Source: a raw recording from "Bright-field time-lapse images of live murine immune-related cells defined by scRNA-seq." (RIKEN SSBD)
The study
The depositors filmed single live mouse cells in bright field, then isolated each with an automated cell picker and profiled it by single-cell RNA sequencing, which gave its type. One set covers three cell lines (T cell, leukemia, hematopoietic progenitor); another covers primary blood CD4+ T, CD8+ T and B cells.

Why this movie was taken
It is one of many recordings pairing a cell's appearance over time with its sequenced type; it was not chosen for any event and may be uneventful. This cell was assigned to the hematopoietic progenitor line; the lines were apparently imaged as a mixture (inferred from the file name). Single panel, greyscale transmitted light, one focal plane, Nikon Ti2-E, 20x objective; brightness is optical contrast and depends on focus, with no fluorescent marker. 30 frames, 1 min apart, 0 to 29 min. The field is 32 x 32 µm, enlarged 4x to 0.08 µm per pixel, with fixed contrast and no frames dropped or averaged. The crop appears re-centred on the cell, so travel across the dish cannot be read. No treatment is recorded; medium, temperature and substrate are unknown.

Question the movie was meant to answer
What do the outline, shape and internal texture of a single live cell of this type look like over 29 min, and do they change?

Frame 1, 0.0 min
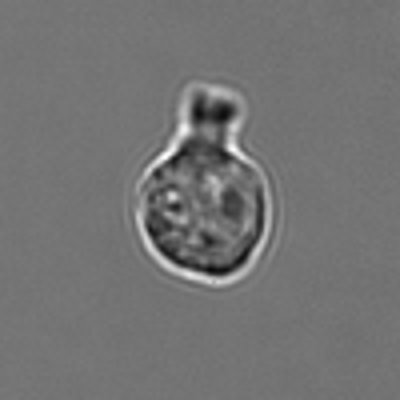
This is a single mouse cell from a hematopoietic progenitor line, a blood-forming cell that usually grows loosely attached or in suspension. Such cells typically carry a large nucleus with prominent nucleoli in a thin rim of cytoplasm. Beneath the membrane, an actin-myosin cortex under tension rounds the cell up; where that tension or the membrane's attachment to the cortex becomes uneven, cytoplasm can be pushed into a bleb, a lobe or a rear stalk (uropod). The recording asks how stable this form is over half an hour, before the cell's RNA is read.

The cell is already polarised: a rounded body about 11 µm across narrows through a neck into a blunt knob roughly 4–5 µm wide. The continuous outline suggests that the knob belongs to the cell, although an adhering fragment is not excluded. Its broad, necked form would fit a uropod or a constricted bleb, but one frame cannot tell which, nor which end leads. The smooth, unbroken edge and richly textured interior suggest an intact cell. The dark oval, about 2 µm across, in one side of the body is possibly a nucleolus, and the small high-contrast spots opposite are probably vesicles or granules; without a label, neither identity is certain.

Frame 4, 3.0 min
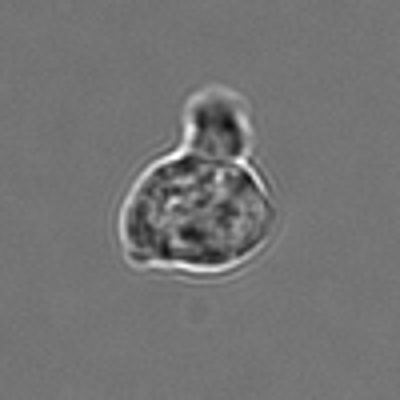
The cell is actively remodelling its body while keeping the knob, so its cortex is working unevenly around the perimeter. The body goes from nearly round to skewed at 1 min, longer along the knob axis at 2 min, then broad and flattened at 3 min (about 12 by 9 µm). By then it has a small bulge at one corner and a blunt point on the opposite flank. Reshaping within a minute, with no obvious overall swelling, probably reflects shifting actomyosin tension that pushes cytoplasm toward weaker cortex, perhaps helped by local actin assembly.

The knob outlasts a typical bleb, which in other cells retracts within a minute or two. That favours a uropod-like lobe, but a thin line across its base from 1 min on could be cortex, overlap or the edge of a separate fragment. The dark oval is no longer distinct, so its nucleolus identity is weaker, although rotation or a focus change could hide it.

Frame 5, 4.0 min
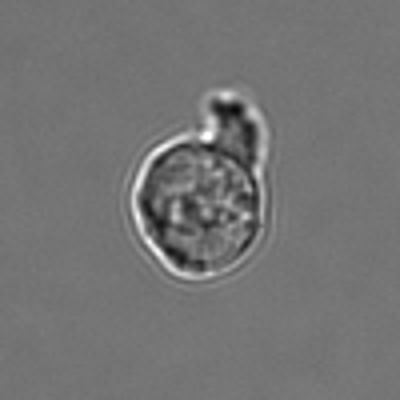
The cell has rounded up again, so the flattening at 3 min was a reversible deformation. The body goes from about 12 by 9 µm to about 10 by 11 µm with a similar projected area, and the corner bulge and opposite point are gone. Their loss within a minute fits short-lived protrusions being pulled back as actomyosin tension evens out around the cortex, though rotation of an irregular cell could add to the change.

The knob does not get drawn in. It now leans, is narrower with a squarer tip, and sits over one shoulder of the body, with a sharp notch on one side and a nearly continuous edge on the other; part of the narrowing may be its tip coming into focus. The line across its base is now a clear dark arc that completes the body's circle. That arc could be a constricting cortex or the edge of a large nucleus excluded from the lobe, but it also keeps a separate attached fragment plausible, which weakens the uropod reading.

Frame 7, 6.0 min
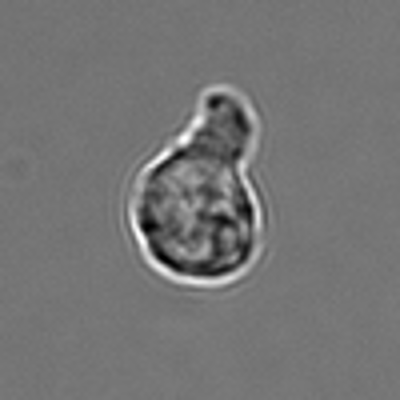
The cell now draws its body out toward the lobe, so the two share a tapering shoulder and the cell becomes pear-shaped. The sharp notch at 4 min opens into a slope by 5 min, and the dark arc that closed off the body breaks up. This continuity strengthens the case that the lobe belongs to the cell and makes a separate fragment less likely. The arc was more probably overlap, tilt or a passing constriction, and cytoplasm may now pass through the neck, though no flow is seen.

The lobe itself is pinched midway at 5 min and smooth at 6 min, which fits contractile cortex squeezing and relaxing around it. Its persistence still favours a uropod-like extension, but direction of travel is unknown. A faint, smooth crescent on the flank at 5 min is gone a minute later, perhaps a brief bleb or an edge out of focus. The body's coarse contents have also rearranged; a dark-rimmed oval about 1.5 µm across, away from the lobe, could be a vacuole or a membrane fold.

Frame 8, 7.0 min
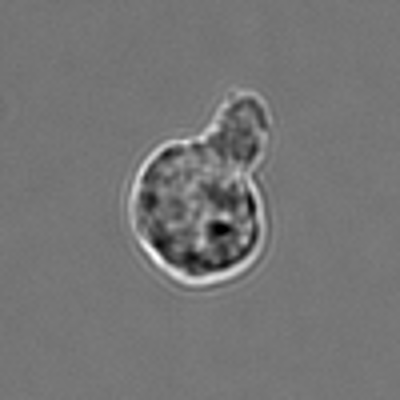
The cell rounds its body up again while keeping the lobe, so the pear shape at 6 min was another passing state like the flattening at 3 min. The sloping shoulder fills out into a convex flank within a minute, leaving a body about 10 by 11 µm, and the lobe tilts toward the opposite side, where the notch sharpens. Uneven cortical tension probably drives this by relaxing on the bulging flank or tightening at the notch, although a slight roll of the cell could also swing the lobe.

This time no dark arc closes off the body: grainy contents run across much of the neck, further favouring a lobe that belongs to the cell. The lobe's edge is fainter and slightly beaded, which could be fine membrane folding or a shift in focus.

Inside the body, the dark-rimmed oval is gone and a compact dark spot under 2 µm across lies near its former upper rim. The oval was therefore not a stable vacuole in this view; the spot could be a granule, a nucleolus or a fold.

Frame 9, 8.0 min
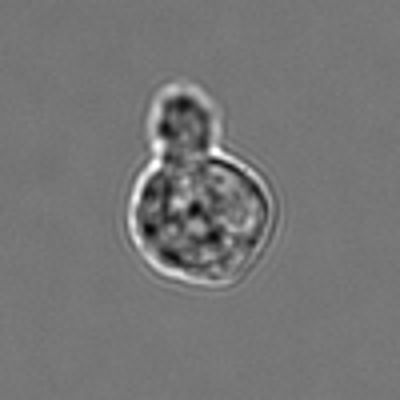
The lobe swings about 40° around the body within a minute while staying joined to it. The cell may have rolled, or its cortex may have contracted on one side of the neck and relaxed on the other. A turn purely within the image plane fits poorly, because the compact dark spot does not follow the lobe; several smaller dark spots now lie near the body's centre and flank. Contents shifting through focus during a roll, or being stirred inside the cell, could both explain this. The lobe's thicker, softer edge suggests that it also moved in height, which favours some roll.

The neck is now indented on both sides, yet grainy material still crosses it without a closing arc, so a connected lobe remains the better reading. The body keeps its size, about 11 by 10.5 µm, with no obvious swelling. A smoother, paler region now occupies the flank beneath one shoulder, bordered by a curved rim; it could be part of the nucleus or granule-poor cytoplasm.

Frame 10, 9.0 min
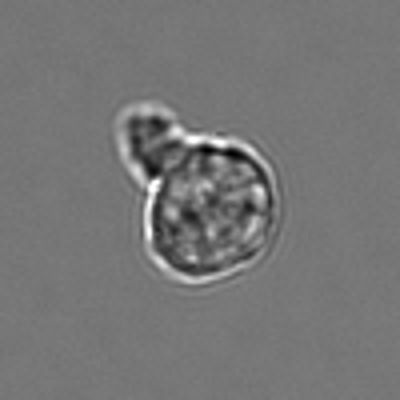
The lobe swings roughly another 30° around the body while the body rounds up, so its attachment is still mobile. The cell probably rolled again or contracted unevenly around the neck; one focal plane cannot separate these. The lobe's edge stays soft while most of the body's is crisp, which suggests that the lobe sits at a different height. It also looks slightly shorter, and a tilt could account for that without any retraction.

A thin dark arc again crosses the lobe's base and continues the body's circle. The open, grainy neck seen at 7–8 min is therefore not constant, and those frames do not settle whether the cytoplasm is continuous. The arc may be overlap, a tightened cortical ring or a boundary with an attached fragment. A second, oblique band enters the lobe from the notch on one side, perhaps a membrane fold or a local constriction.

The body's coarse dark spots give way to finer mottling and the smooth flank region is lost, fitting a roll or internal mixing. The body stays about 10 by 11 µm, with no obvious swelling.

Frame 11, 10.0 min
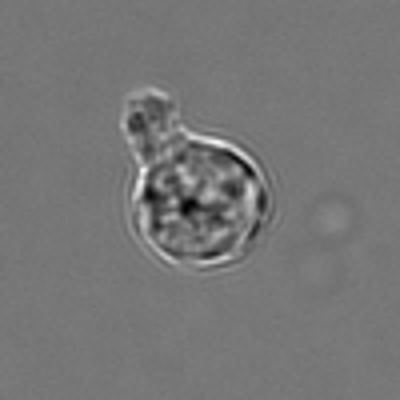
The cell stops the fast swing of its lobe and reverses it slightly, by roughly 10–15°, while it changes its neck and one flank; the lobe is wobbling about its base rather than circling the body. It now stands out as a straighter, stalk-like extension about 5 µm long and 4 µm wide. Its edge turns from thick and soft to thin and crisp, so it has probably tilted back toward the focal plane, and its apparent shortening at 9 min need not have been retraction. The dark arc at its base breaks up and grainy texture crosses the neck, again favouring a lobe that belongs to the cell. A dark spot about 1.4 µm wide inside the lobe is probably a granule or small organelle.

On the flank away from the lobe, a thin crescent with dark patches lies outside an inner pale rim that was already hinted at. This may be a shallow bleb, where membrane lifts off the cortex, or two edges at different heights. The body remains about 10.5 µm across, without obvious swelling.

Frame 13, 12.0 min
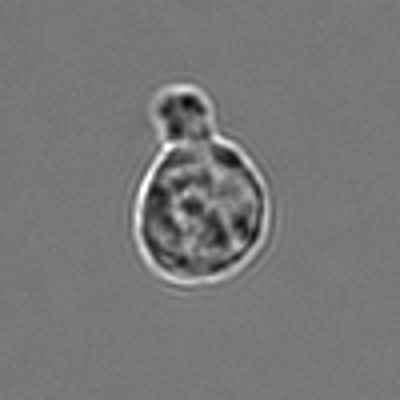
The cell first stretches its lobe, then gathers it into a compact knob as the body tapers toward it, so both ends are still being remodelled. At 11 min the lobe is about 6 µm long, with a small, beaded cap beyond a waist. By 12 min the cap is gone and the lobe is a rounded knob about 4.5 µm long with darker contents. The cap was possibly a bleb that the contractile cortex pulled back in, but the lobe's edge also thickens and softens, so a tilt could account for part of the shortening.

On the opposite flank, the crescent seen at 10 min becomes a ragged, slightly indented edge and then a smooth contour. That order fits a shallow bleb collapsing as the cortex reforms beneath it, and supports that reading over a mere height difference, though focus still matters.

The body is now egg-shaped, about 10.5 by 11.5 µm, echoing the pear shape at 6 min. The lobe turns only about 10° per minute, and no complete dark arc seals the neck.

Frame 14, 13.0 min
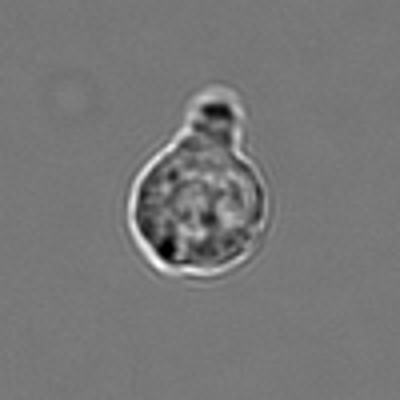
The cell widens the junction between body and lobe, as its cortex probably relaxes on one side of the neck. One notch opens into a long sloping shoulder while the other stays a sharp corner, and grainy contents run across with no closing arc, much as at 6 min. This again supports one connected cell, though no flow is seen. The lobe also swings about 20°, faster than in the last few minutes, and its soft, thick tip suggests that it still lies at a different height, so some roll is likely.

Opposite the lobe, the smooth contour of 12 min becomes flattened and slightly dented beside a new dark spot just over 1 µm across. Cortex pulling inward locally could do this; the spot may be a granule or a fold. A fainter, broken edge nearby could be thin membrane or tilt.

The lobe's contents now form a dark band near its tip, and the body's coarse patches become finer, fitting mixing or roll. The body is rounder, about 11 µm across, without obvious swelling.

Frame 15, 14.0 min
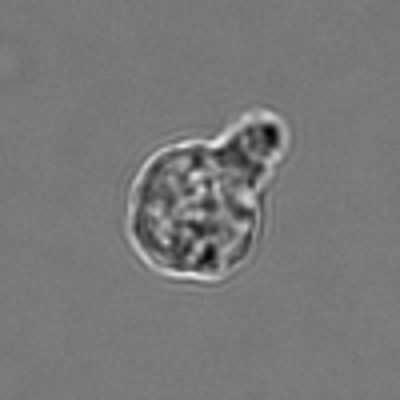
The cell swings its lobe about 30° around the body, in the same direction but faster than over the last few minutes, and fills out the long sloping shoulder of 13 min into a convex flank. The body's contents do not turn with the lobe: no flat rotation brings their pattern back into register, and the dark spot opposite the lobe cannot be followed securely. A rigid turn in the image plane is therefore unlikely. The cell probably bent as cortex shortened on the flank facing the swing, or rolled partly out of the plane while its contents remixed; a roll about its own long axis alone would not change the lobe's bearing.

The lobe's dark material stays at its tip, now as a compact patch, so the lobe probably moves largely as a unit. Its base is broad, about 5 µm, and grainy contents cross it without a closing arc. A sharp notch and a pinch remain on the side it leans toward, where cortical contraction is plausible.

The body's mottling becomes coarser, fitting roll or internal mixing, while the body remains about 10.5–11 µm across.

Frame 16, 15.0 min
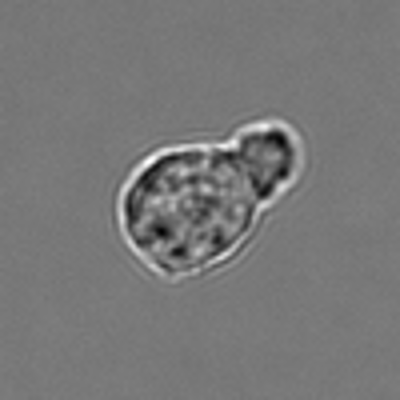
The cell compacts its lobe and draws its body out along the lobe axis, repeating the taper of 6 and 12 min. The lobe shortens to about 4 µm while its base remains broad, and the body lengthens to about 11.5 by 10 µm. Both flanks straighten and a blunt corner forms on the end away from the lobe. Uneven cortical tension could flatten the flanks and leave a corner where cortex is weaker or locally held, though tilt may account for part of the lobe's shortening.

The neck reverses its asymmetry: the notch on the side the lobe leaned toward opens into a shallow angle, while the opposite side becomes a sharp step. The swing slows to about 15°. Sustained contraction at the old notch now looks less likely.

The lobe's dark tip patch becomes a patchy rim around a paler centre, so its contents or focus changed. A dark arc marks only part of its base, leaving continuity likely but unproven. Several dark spots replace the single prominent one opposite the lobe, fitting roll or mixing.

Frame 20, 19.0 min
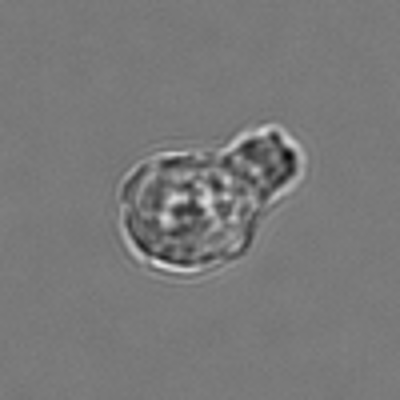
The cell goes through a burst of cortical reshaping and probably one bleb, yet keeps its lobe. The corner opposite the lobe rounds off by 16 min. At 17 min the body is wedge-shaped, with a flattened shoulder, a ragged lobe tip and oblique lines across the interior, possibly surface folds as the cortex contracts.

At 18 min a smooth, granule-poor bulge about 4 µm long protrudes from the flank beside the lobe, outside an inner boundary that continues the body's curve. Cytosol pushing membrane off the cortex would produce this form. By 19 min only a low, grainier bump remains, consistent with cortex reforming and drawing it in, although a thin ruffle or roll could look similar.

The lobe swings onward, then back, ending near its 15 min bearing, so it wobbles rather than steadily circling. Grainy contents now cross its broad base without a closing arc, supporting continuity. Bright spots under 1 µm at 18 min, perhaps refractile vesicles, are not recognisable a minute later.

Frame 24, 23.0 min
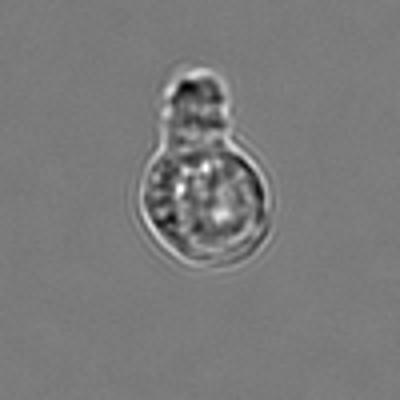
The cell passes through another burst of cortical contraction and recovery, ending round-bodied with a long, stalk-like lobe. At 20 min its body is pulled into an angular wedge that funnels broadly into the lobe; a faint curved edge stays inside the body, perhaps the nucleus, too large to enter. The smooth funnel favours one connected cell, though a projected outline cannot prove shared cytoplasm, so the dark arc across the base at 21 min is more likely overlap, a constriction or that inner edge than a fragment boundary.

At 21 min one end is pointed and a cleft cuts the flank beside the lobe, as uneven actomyosin contraction could produce. The body rounds by 22 min, when a granule-poor crescent about 1 µm thick lies outside an inner rim. By 23 min the crescent lies farther from the lobe, fitting a shallow bleb moving around the cortex or an off-centre nucleus shifting as the cell rolls.

The lobe first swings about 20–25°, then reverses by about 85° over three minutes, fastest at the end. Its new cross-bands may be folds or compacted contents.

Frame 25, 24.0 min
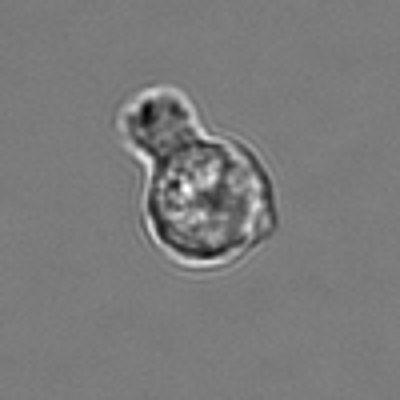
The cell shortens and thickens its lobe while one flank pulls out into an angular point, so its cortex is still contracting unevenly. The lobe goes from about 6 by 4.5 µm to about 5 by 5 µm. Contractile cortex drawing the stalk in could do this, although its softer edge suggests tilt as well. Its cross-bands fade but the dark tip material stays, so the bands were probably passing folds or compaction rather than fixed structures.

The lobe swings on by nearly 30° in the same direction, bringing the sweep since 20 min to about 110°, and the granule-poor crescent shifts around the body the same way. That fits partial turning of the whole cell better than a bleb travelling independently, although the mottled contents cannot be matched between the two minutes to confirm it. The crescent now ends in a thin-walled corner outside a pale inner rim, possibly a bleb crumpling as cortex reforms, or membrane held at a small attachment.

A patchy dark arc again crosses the lobe's base, probably overlap or constriction given the earlier open funnel. The body stays about 10 µm across, without obvious swelling.

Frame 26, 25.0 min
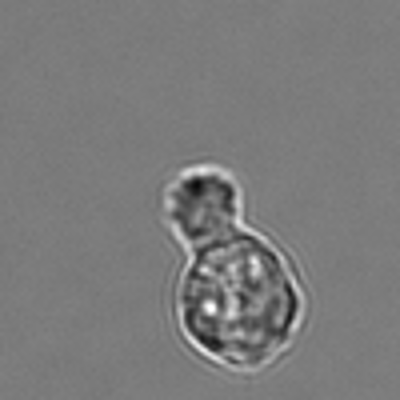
The cell pulls in the angular corner of 24 min and draws itself out along its axis, with the body about 10 by 11 µm and the lobe lengthening by nearly 1 µm. The thin-walled corner and its pale inner rim give way to a dark-edged, blunt flank, as a bleb drawn back by reforming cortex would look. A low point now marks the end opposite the lobe, so cortical tension is still uneven. The lobe's extension could be cytoplasm squeezed into it, or a lobe lying flatter in the image plane.

The lobe swings back by only about 10°, ending the long sweep of the last four minutes, and the flank features do not turn with it, which weakens whole-cell turning as the explanation. Dark tip material persists in the lobe, although a fairly complete dark arc again crosses its base; given the earlier open funnel, overlap or constriction remains more likely than a fragment boundary.

The field is centred on the lobe in this frame rather than on the whole cell, so the cell's changed position says nothing about migration.

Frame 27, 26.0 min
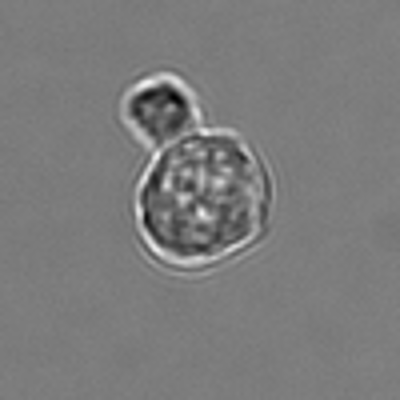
The cell rounds its body to about 10.5–11 µm and lifts a shallow, granule-poor crescent, about 1 µm thick, from one flank outside a pale inner rim. This is the same flank that was dark-edged and blunt at 25 min, so cortex there may be weak enough to bleb again, although an off-centre nucleus or two edges at different heights would look similar. The low point opposite the lobe is gone, as if tension has evened out there.

The lobe swings only about 5° and loses most of the length it gained a minute earlier, its dark material now forming a rim around the tip. A thin pale edge now crosses most of its base, continuing the body's outline. Tight constriction or overlap could produce this; it weakens the case for open cytoplasm at this moment, despite the funnel at 20 min.

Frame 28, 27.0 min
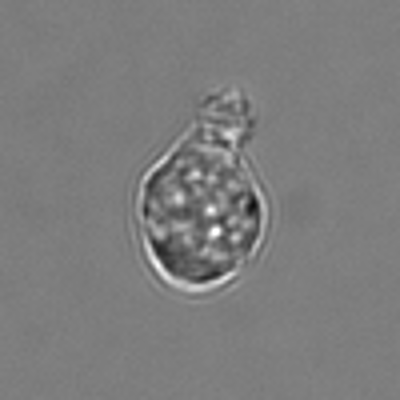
The cell draws its body out toward the lobe again, from nearly round to a pear about 10 by 11.5 µm, as at 6, 12 and 20 min. One flank becomes a long straight shoulder running up to the lobe's base, as membrane and cortex pulled taut there would look. This favours a connected lobe, although a pale edge still crosses its base, so open cytoplasm remains unproven.

The lobe swings about 40° and keeps its size, near 4.5–5 µm, but its smooth edge turns ragged and bands cross it. Contracting cortex could crumple its membrane, as the bands at 23 min hinted, but a tilt to another height could also remove the crisp rim.

The granule-poor crescent is gone, fitting either a bleb pulled back by reforming cortex or a roll. Bright spots under 1 µm, possibly refractile vesicles, stand out in the body, while the end opposite the lobe is smoother and darker; a roll or internal mixing could cause both. The body's still mostly crisp outline gives no sign of rupture.

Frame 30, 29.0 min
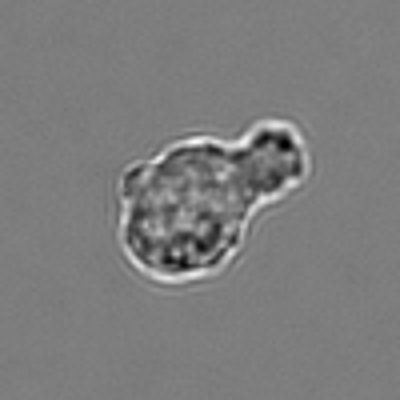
The cell smooths its lobe and reopens the neck in outline, then puts out a small new bump, so its cortex is still active as the recording ends. The lobe's crisp rim and dark tip return at 28 min, so the ragged edge at 27 min was more likely tilt than crumpled membrane. A seam then splits the lobe, and the flank below it is flat and wavy, as locally contracting cortex could produce. By 29 min the seam is gone, the lobe has swung about 35–40°, and grainy contents cross a broad, concave neck with no closing arc, again favouring one connected cell.

The bump, about 2 µm wide and on the flank away from the lobe, is probably a bleb, though roll could reveal an existing fold. Coarse dark patches now gather opposite the lobe, fitting roll or internal mixing.

Over 29 min the body deformed and recovered without obvious swelling, while the uropod-like lobe persisted; its function and the direction of travel remain unknown.

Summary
This blood progenitor-line cell behaves as a round body whose contractile cortex is repeatedly unbalanced, while one lobe persists. A tensed actomyosin cortex normally rounds such cells; where tension or membrane attachment is uneven, cytoplasm bulges or is squeezed. No marker shows this here, so the mechanism is inferred.

The body, about 10–11 µm across, flattened at 3 min and rounded by 4 min. It became pear-shaped or tapered toward the lobe at 6, 12, 15 and 27 min, and wedge-shaped at 17 and 20 min, usually recovering within minutes. A probable bleb stood out at 18 min and had shrunk by 19 min; other thin crescents or bumps appeared at 10, 22–24, 26 and 29 min. The lobe, about 4–6 µm long, lengthened, shortened and swung to and fro: about 70° one way over 7–9 min, more than 110° back by 16 min, and about 110° over 20–24 min. It never circled the body. Bending at the neck, tilt and rolling out of the plane could all contribute; a rigid flat turn is unlikely, because the body's contents did not turn with the lobe. There was no obvious swelling, rupture or completed division.

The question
The movie answers this partly. It clearly shows a rounded body with a persistent lobe (0, 8, 13, 24 and 29 min), and an outline that changes within a minute yet returns to a similar form. Projected area stays within about 10% of its mean, although one focal plane cannot give volume. The interior stays coarsely mottled, but the pattern one minute later is no more alike than the pattern nine minutes later, so individual spots cannot be followed, and roll, focus change and real internal movement remain unseparated. Nucleus and organelles are not identified. Travel cannot be read from the re-centred crop, and one cell cannot show what is typical of the line.

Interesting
1. The lobe lasts all 29 min while smaller bulges come and go. It could be a uropod: cultured human CD34+ progenitors form a rear uropod carrying CD43, CD44 and moesin (PMC2794375). However, no ruffled leading edge is evident opposite the lobe here, unlike in a polarised leukemia cell of the same dataset, so a uropod without active migration or a large stable bleb is also possible. Another cell of this line carries a similar lobe, loses it and forms one again within half an hour, which supports a protrusion of the cell's own. An attached fragment is unlikely but not excluded; the line that sometimes crosses the neck is weak evidence for one, because the leukemia cell shows the same line across its joined tail. Membrane dye with photobleaching of cytosolic GFP would test continuity; CD44 or phospho-ERM staining and uncropped tracking would test uropod identity.

2. Dark material recurs near the lobe's tip (0, 13, 24, 29 min) and fades when the lobe's edge turns thin and faint (7, 11, 22, 27 min). Much of it may therefore be the optical effect of a raised, rounded tip. Organelles remain possible, since lysosomes move to the uropod in dendritic cells (PMC8184920), but confidence is low. Organelle dyes in z-stacks would test it.

3. Flank crescents and bumps suggest recurring weak cortex. Confidence is moderate for blebbing at 18–19 min, low elsewhere, where an off-centre nucleus is possible. LifeAct, membrane and DNA labels, imaged every few seconds with and without blebbistatin, would separate these.

